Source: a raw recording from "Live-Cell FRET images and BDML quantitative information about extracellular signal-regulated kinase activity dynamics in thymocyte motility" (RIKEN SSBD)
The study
Two-photon time-lapse imaging (840 nm) of mouse T-lineage cells carrying a nuclear ERK biosensor (Lck-EKAREV-NLS), in a lymph node, a thymic lobe and thymic slices. In overlay experiments, sorted thymocytes, with or without the MEK inhibitor U0126, were seeded onto unlabelled C57BL/6 thymic slices.

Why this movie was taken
It is one of several control recordings of CD4/CD8 double-positive thymocytes in the cortex, without inhibitor, to set beside U0126-pretreated cells filmed on other dates. Green is CFP + FRET channels, magenta red-channel autofluorescence, blue probably collagen second harmonic (channel identities inferred). Labelled thymocytes are few, sometimes dim, smooth green discs about 5-7 µm across. White or magenta bodies (dendritic cells according to the paper) and small green specks or clusters are inferred to be host autofluorescence. Colour and brightness do not report ERK activity here. Maximum projection of 21 planes 2 µm apart, so cells can enter or leave in depth; 40 frames about 39.8 s apart, 0 to 25.9 min; field 127 µm wide. Contrast is fixed, the brightest bodies are clipped, and tissue and focus drift are not corrected.

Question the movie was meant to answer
How, if at all, do double-positive thymocytes move in the cortex without MEK inhibition?

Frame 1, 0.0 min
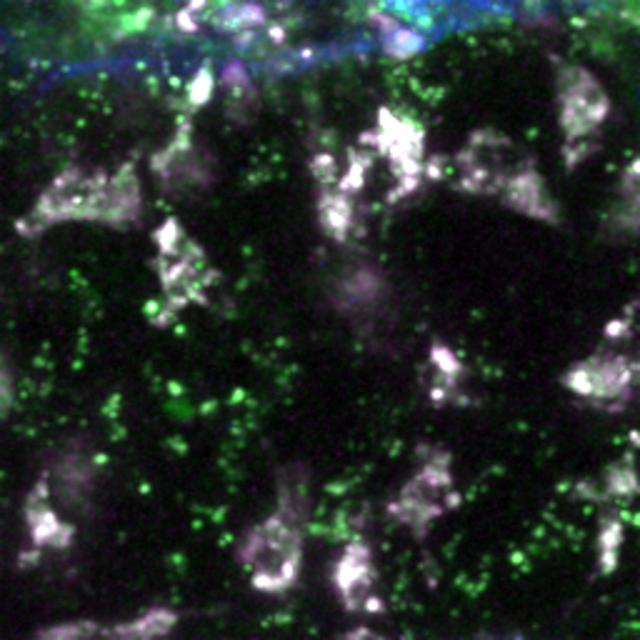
This is the outer cortex of a thymic slice, where CD4/CD8 double-positive thymocytes crawl through a packed crowd of unlabelled host thymocytes and a mesh of epithelial cells, testing their T-cell receptors on self-peptide–MHC. From other work, most double-positive cells wander slowly and without strong direction, driven by actomyosin, whereas strong receptor engagement can slow or stop them. ERK lies downstream of that receptor, so this uninhibited recording gives the baseline motility against which MEK blockade can be judged.

Probable collagen second harmonic marks the capsule or a septum along one edge of the tissue. Beneath it, large, irregular autofluorescent host cells, some with dark, nucleus-sized hollows and granular cytoplasm, are dendritic cells according to the paper, though cortical macrophages filled with lysosomal debris would look similar. The small specks are probably autofluorescent granules in other stromal cells. The dark spaces are not necessarily empty: unlabelled thymocytes would be invisible there.

Seeded cells are scarce. The best candidate is one dim, smooth disc about 5 µm across, roughly 65–70 µm below the collagen among the granule clusters, consistent with a biosensor-filled nucleus. One frame cannot show whether it is moving, paused or even alive.

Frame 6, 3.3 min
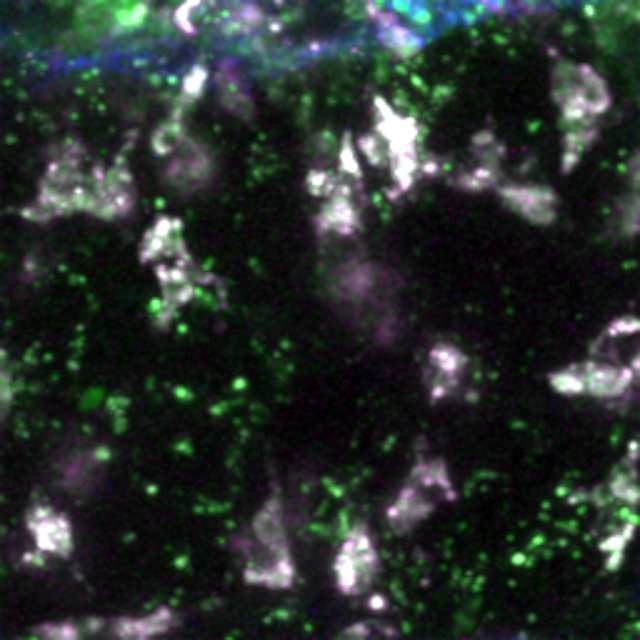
The double-positive thymocyte is alive and crawling: the dim disc flagged at the start travels about 17 µm roughly parallel to the capsule, while nearby granules shift only 1–2 µm, mostly the other way, so drift cannot account for it. It averages about 6 µm/min until 2.7 min, when its nucleus looks stretched, then rounds up and barely advances in the last 40 s. The stretch fits a nucleus squeezed between packed neighbours, probably pushed or pulled by actomyosin; the halt could be a routine pause, an obstacle or a brief receptor contact. ERK's part cannot be read here.

Another dim, smooth profile appears beside a large host cell near the capsule only at 0.7 min, possibly a thymocyte passing through the imaged depth.

The host cells stay in place but remodel within minutes: one develops a ring around a dark hollow, while another loses its ring and narrows. They may be enclosing unlabelled cells or simply moving their processes; dendritic cells or macrophages could do either.

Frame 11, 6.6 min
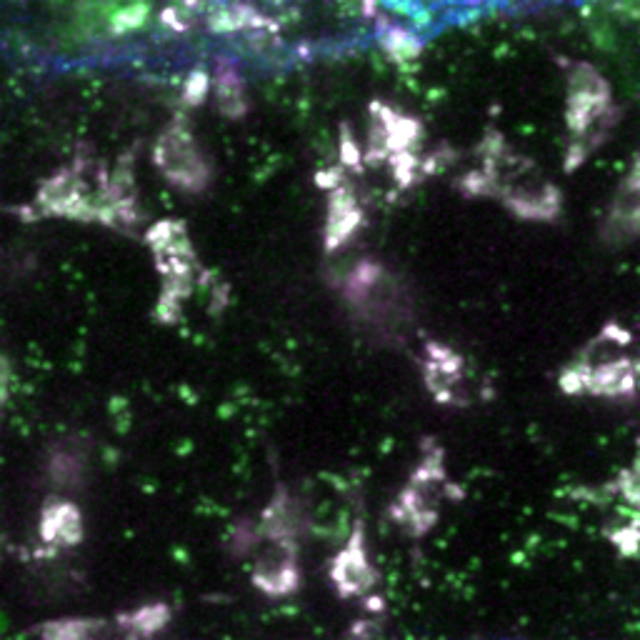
The first double-positive thymocyte has switched from travelling to local wandering. It steps about 4 µm along the capsule, turns back and toward it by another 4 µm, then makes moves of just under 2 µm, ending only about 4 µm from its 3.3 min position by 6.0 min. It changes shape and keeps shuffling, so this is a confined, low-persistence phase rather than a dead stop. An obstacle or a brief receptor contact could cause it. By 6.6 min it is no longer visible, probably having left the imaged depth.

A second smooth, labelled profile, probably another thymocyte, appears deeper in the cortex at 4.0 min beside an elongated host cell. It advances about 6.5 µm in 40 s, then doubles back, covering roughly 15 µm in 2 min (about 7 µm/min), and is cut by the field edge at 6.6 min. Its quick turnaround suggests searching without a steady directional cue.

The host cells remain anchored while dark hollows open in at least three of them, perhaps as they fold around, or engulf, unlabelled thymocytes.

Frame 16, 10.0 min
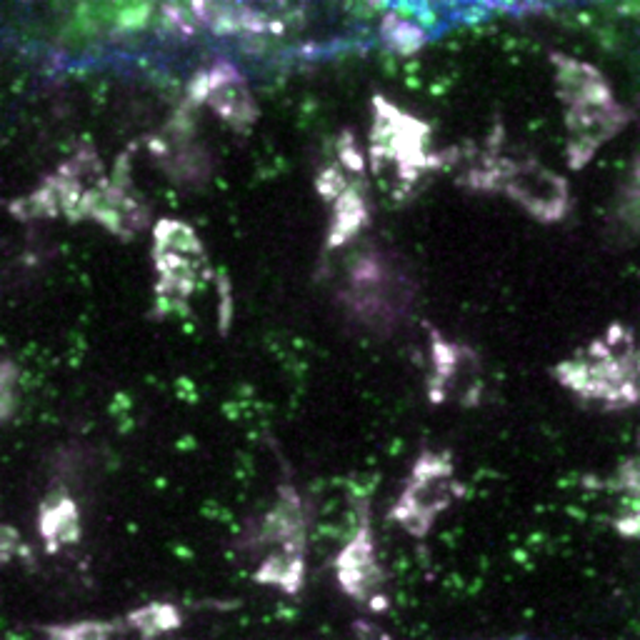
A labelled double-positive thymocyte pauses in the mid-cortex, about 12 µm inside the field edge. It comes up faintly at 7.3 min, is a clear, smooth oval of about 5–6 µm from 8.0 to 9.3 min, and shifts only about 1 µm in those 80 s, less than 0.2 µm of it in the second half. By 10.0 min only a fainter patch remains, so it is probably sinking out of the imaged depth. A routine pause, an obstacle or a receptor contact could hold it. It appears about 11 µm from where the first thymocyte was lost, so it may be that cell returning at an ordinary crawling pace rather than a third one. The earlier deep thymocyte has not departed cleanly either; a similar profile stays clipped by the field edge until 9.3 min, consistent with lingering rather than running.

The host cells hold their ground and reshape their processes. One draws its side arm into a thin, smooth blade about 11 µm long, bordering a thymocyte-sized dark gap; another loses its hollow by 8.6 min, while a third's sharpens into a ring. Closure within minutes is too fast for digestion of an engulfed cell, which favours processes moving around, or briefly holding, unlabelled neighbours.

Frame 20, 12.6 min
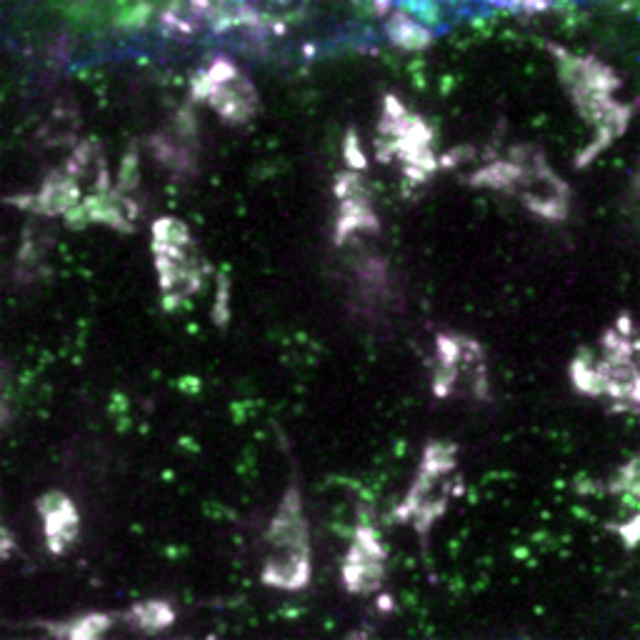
The paused double-positive thymocyte is lost: a last faint trace remains at its site at 10.6 min and none at 11.3 min. No other labelled cell can be followed through this interval, so it adds little to the motility baseline. The absence reflects sparse, dim seeding and cells leaving the imaged depth, and does not mean arrest. Two soft, dim profiles at opposite field edges fade by 12.6 min, but they are too blurred to tell thymocytes from out-of-plane host cells.

The host dendritic cells or macrophages stay anchored while their outlines keep changing. A deep cell with a ring around a dark hollow at 10.6 min elongates from 11.3 min, and a faint beaded thread that already trailed from it fills in as a continuous thin tail. Its neighbour smooths into a teardrop. Near the capsule, a triangular cell holds its shape until 12.0 min, then becomes notched, with a narrow leg about 8 µm long by 12.6 min. A mid-cortical cell arches over a dark gap.

Actin-driven protrusion and retraction probably shape these processes, perhaps as unseen thymocytes squeeze past. The nearby granule clusters keep their arrangement, which argues against bulk tissue deformation. One upper hollow persists throughout, so longer holding or engulfment remains possible there.

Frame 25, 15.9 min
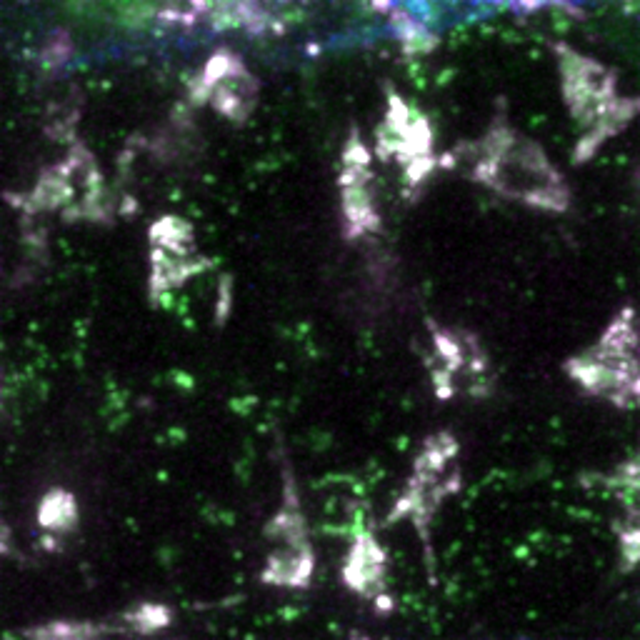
Labelled double-positive thymocytes are probably passing back into the imaged depth of the deeper cortex. From 14.6 min a faint, smooth profile near a string of granules shifts about 4 µm by 15.3 min and about 2 µm more by 15.9 min, when it looks stretched; that is about 4 µm/min, a little below the first thymocyte's early pace. By 15.9 min a second one, about 5 µm across, lies beside the thin tail of the teardrop-shaped host cell. Both are too dim and brief to count as firm tracks.

The host cells stay anchored while their shapes change. Near the capsule, the cell with the persistent hollow spreads into a polygon, mainly by 14.6 min, and its hollow widens to roughly twice its starting width. A stable host nucleus would not readily explain that; the cell may be stretching around one or more unlabelled thymocytes, or flattening. Its neighbour loses its lower cup and becomes a slim column, while a mid-cortical cell extends a side arm toward the thin blade and keeps it there. Such asynchronous changes fit local actin-driven remodelling, though crowding by unseen thymocytes could contribute.

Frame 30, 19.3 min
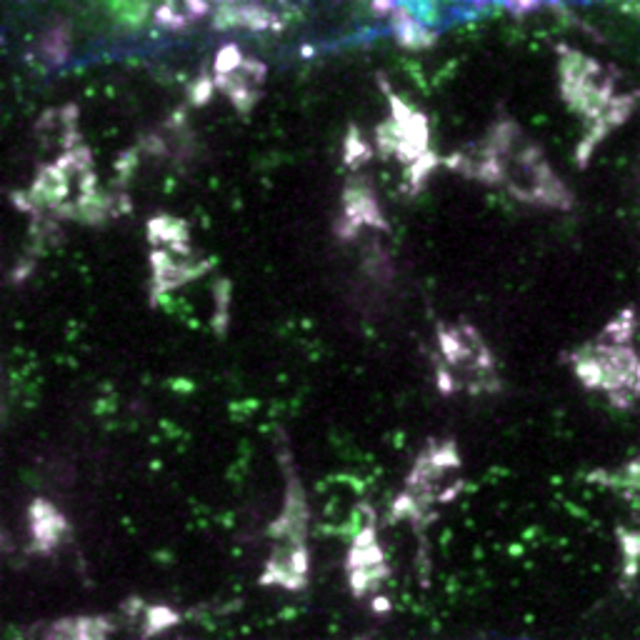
Two probable double-positive thymocytes move in the deeper cortex in contrasting ways. One, first seen beside the teardrop cell's tail, wanders: it shifts about 10 µm toward the capsule by 17.9 min, stretches to about 11 µm at 18.6 min, then falls back, ending about 5–6 µm from its start. Its path averages 6–7 µm/min with little net gain, much like the first thymocyte's local phase. The long, thin shape fits a nucleus squeezed between packed neighbours. The other, first seen at 16.6 min beyond the granule string, travels about 12 µm roughly parallel to the capsule in 2 min, about 6 µm/min with hardly a turn, and is pressed thin beneath a large bright host cell by 19.3 min. Nearby granules barely move, so drift does not explain either. Both are dim, so different cells crossing the imaged depth could still be joined by mistake.

The slim, columnar host cell thins at its waist at 16.6 min and parts by 17.3 min, the upper piece briefly reaching toward its bright neighbour; the lower piece spreads into two short legs. A 2–3 µm gap remains. The cell may have drawn cytoplasm away from its waist around an unseen thymocyte; a thin bridge could persist, or two overlapping cells could have separated. The neighbour meanwhile extends a spike toward the capsule, while nearby hosts stay anchored, favouring local remodelling over drift.

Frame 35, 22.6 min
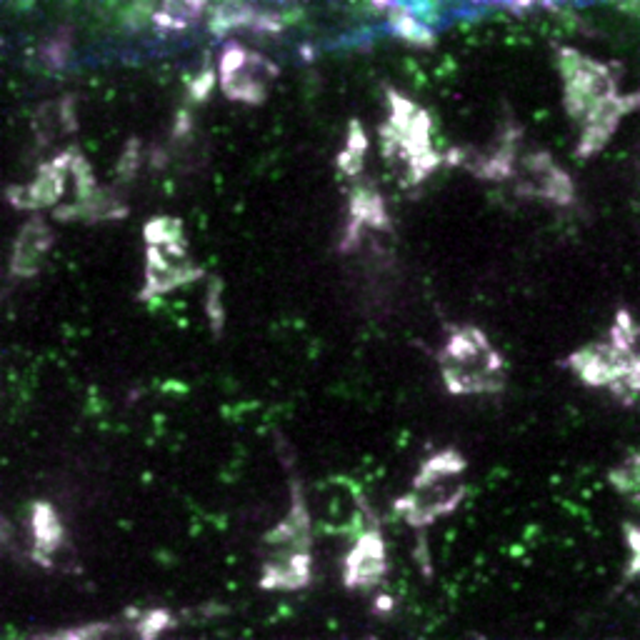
The probable double-positive thymocyte near the teardrop cell's tail keeps searching. It climbs back toward the capsule by about 14 µm between 19.3 and 21.9 min, nearly stops for the last 40 s of that, then turns and steps about 6–7 µm along the capsule by 22.6 min. Move, pause and turn within three minutes fits a low-persistence walk, though the profile is dim and blurs at 20.6 min. A second smooth profile, beside the deep cell with the hollow and thin tail, appears at 20.6 min, lies about 5 µm away toward the capsule by 21.3 min, and is then lost. If both sightings are one cell, it moved 7–8 µm/min, near the first thymocyte's pace, while nearby granules barely shift. One step says nothing about persistence.

The host cells stay anchored but keep opening and closing hollows. The deep cell curls into a hooked ring, while the mid-cortical cell extends a basal blade to about 12 µm by 20.6–21.3 min, then shortens it slightly as its outline closes. Near the capsule, the polygonal cell's long-lived ring breaks as its outer wall thins, leaving two parts. That weakens my earlier suggestion of engulfment there; processes folding around passing, unlabelled thymocytes are likelier. The columnar cell's gap persists, so it was not a momentary fluctuation.

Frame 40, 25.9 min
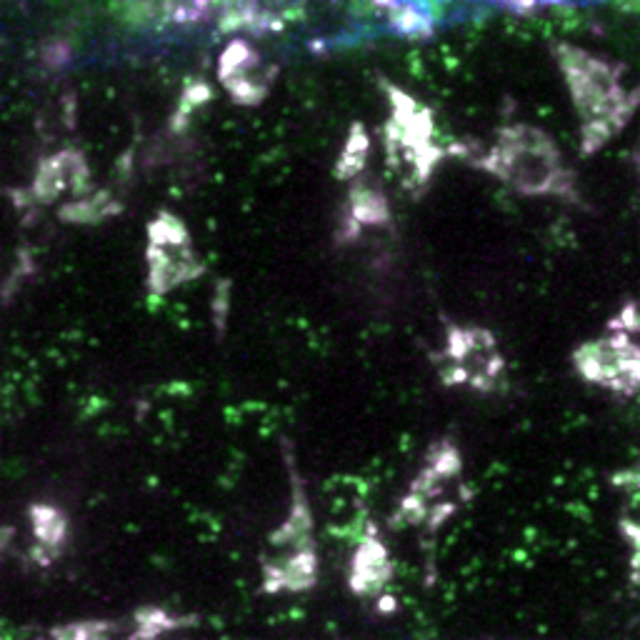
The wandering double-positive thymocyte candidate fades at 23.2 min and is gone by 23.9 min, probably out of the imaged depth. At the very end another probable one emerges: a smooth profile hugging a compact host cell near the field edge at 25.2 min is a separate disc, about 5 µm across and about 6 µm away toward the capsule, at 25.9 min. That would be 8–9 µm/min, perhaps a cell leaving a contact, but it is one step. A faint spot deep in the cortex that stays within about 2 µm is more likely an out-of-focus granule than a paused cell.

The host cells keep remodelling in place. Beyond the bright, spiked cell near the capsule, the two-part host cell fills its gap from 23.2 min and has a complete ring around a hollow about 5–6 µm wide by 25.9 min. Such reversibility favours processes wrapping around unlabelled thymocytes over digestion, although a nucleus coming into view remains possible. The deep hooked cell's hollow narrows by 23.9 min, then partly reopens; the mid-cortical cell becomes more compact, and a cell at the field edge withdraws its pointed tip.

Overall, uninhibited cortical double-positive thymocytes can move: the clearest track ran at about 6 µm/min, then wandered locally, and dimmer cells kept a similar pace. These are too few for a population speed, and ERK's role needs the comparison with U0126-pretreated cells.

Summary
In the thymic cortex, double-positive thymocytes crawl among packed neighbours and antigen-presenting stroma. From other work, they move at 6–8 µm/min before positive selection (PMC4528182), and strong receptor engagement stops them within minutes (PMC3660248). Here, one labelled thymocyte travelled about 17 µm roughly parallel to the capsule, averaging about 6 µm/min until 2.7 min. Its nucleus looked stretched, then rounded as it slowed. It then wandered locally, ending by 6.0 min only about 4 µm from its 3.3 min position, and was lost by 6.6 min, probably in depth. A second advanced about 6.5 µm and doubled back between 4.0 and 6.6 min. A third, or the first returning, held almost still from 8.0 to 9.3 min and faded by 10.6 min. From 14.6 min dimmer profiles reappeared: one wandered from 15.9 to 23.2 min, covering about 45 µm for a net 10 µm; another ran about 12 µm between 16.6 and 18.6 min.

The large autofluorescent host cells, dendritic cells or possibly macrophages, stayed anchored for 25.9 min while remodelling. Hollows opened and closed, and processes extended and retracted, including a separation at 17.3 min and a complete ring by 25.9 min.

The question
The movie answers it partly. Without MEK inhibition, cortical double-positive thymocytes can move, alternating runs with pauses and confined, low-persistence wandering. The clearest evidence is one cell's run (0–2.7 min), slowing by 3.3 min and local phase (to 6.0 min); nearby granules shifted only 1–2 µm, mostly the other way, during its run. The turn at 4.0–6.6 min and the 80 s pause at 8.0–9.3 min are also clear but short. The dim tracks at 15.9–23.2 and 16.6–18.6 min both run at about 6 µm/min and agree, but joining their sightings is tentative. The gap from 11.3 to about 14 min reflects scarcity, not arrest. Few cells, with movement in depth unmeasured, cannot give a population speed or moving fraction. ERK's role cannot be judged without the U0126 recordings.

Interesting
1. Host-cell hollows are reversible: one near the capsule widened by 14.6 min, broke open by 22.6 min, and closed into a complete ring again by 25.9 min. The cell may briefly wrap unlabelled thymocytes, though nuclei or dying cells being engulfed could look similar. Confidence is moderate for remodelling, low for wrapping. Densely label thymocytes and host membranes, with a death reporter.

2. The teardrop cell's thin tail, a faint thread at first and distinct from about 4.6 min, lasts to 25.9 min while its body changes. It may be a lasting sampling process or an adhesion to stroma. Confidence is high for persistence, low for function. Label actin and extracellular matrix, then cut the tail by laser and look for recoil.

3. Granule strands between the deep-cortical cells rearrange slowly: separate bars at first, an arch from about 6 min, and a ring from about 10 min onward. They lack the red autofluorescence of the large host cells, so they could mark a separate cell, perhaps epithelial or a macrophage, bending around a neighbour. Confidence is moderate for a distinct source, low for identity. Stain afterwards for keratin, macrophage and lysosomal markers.

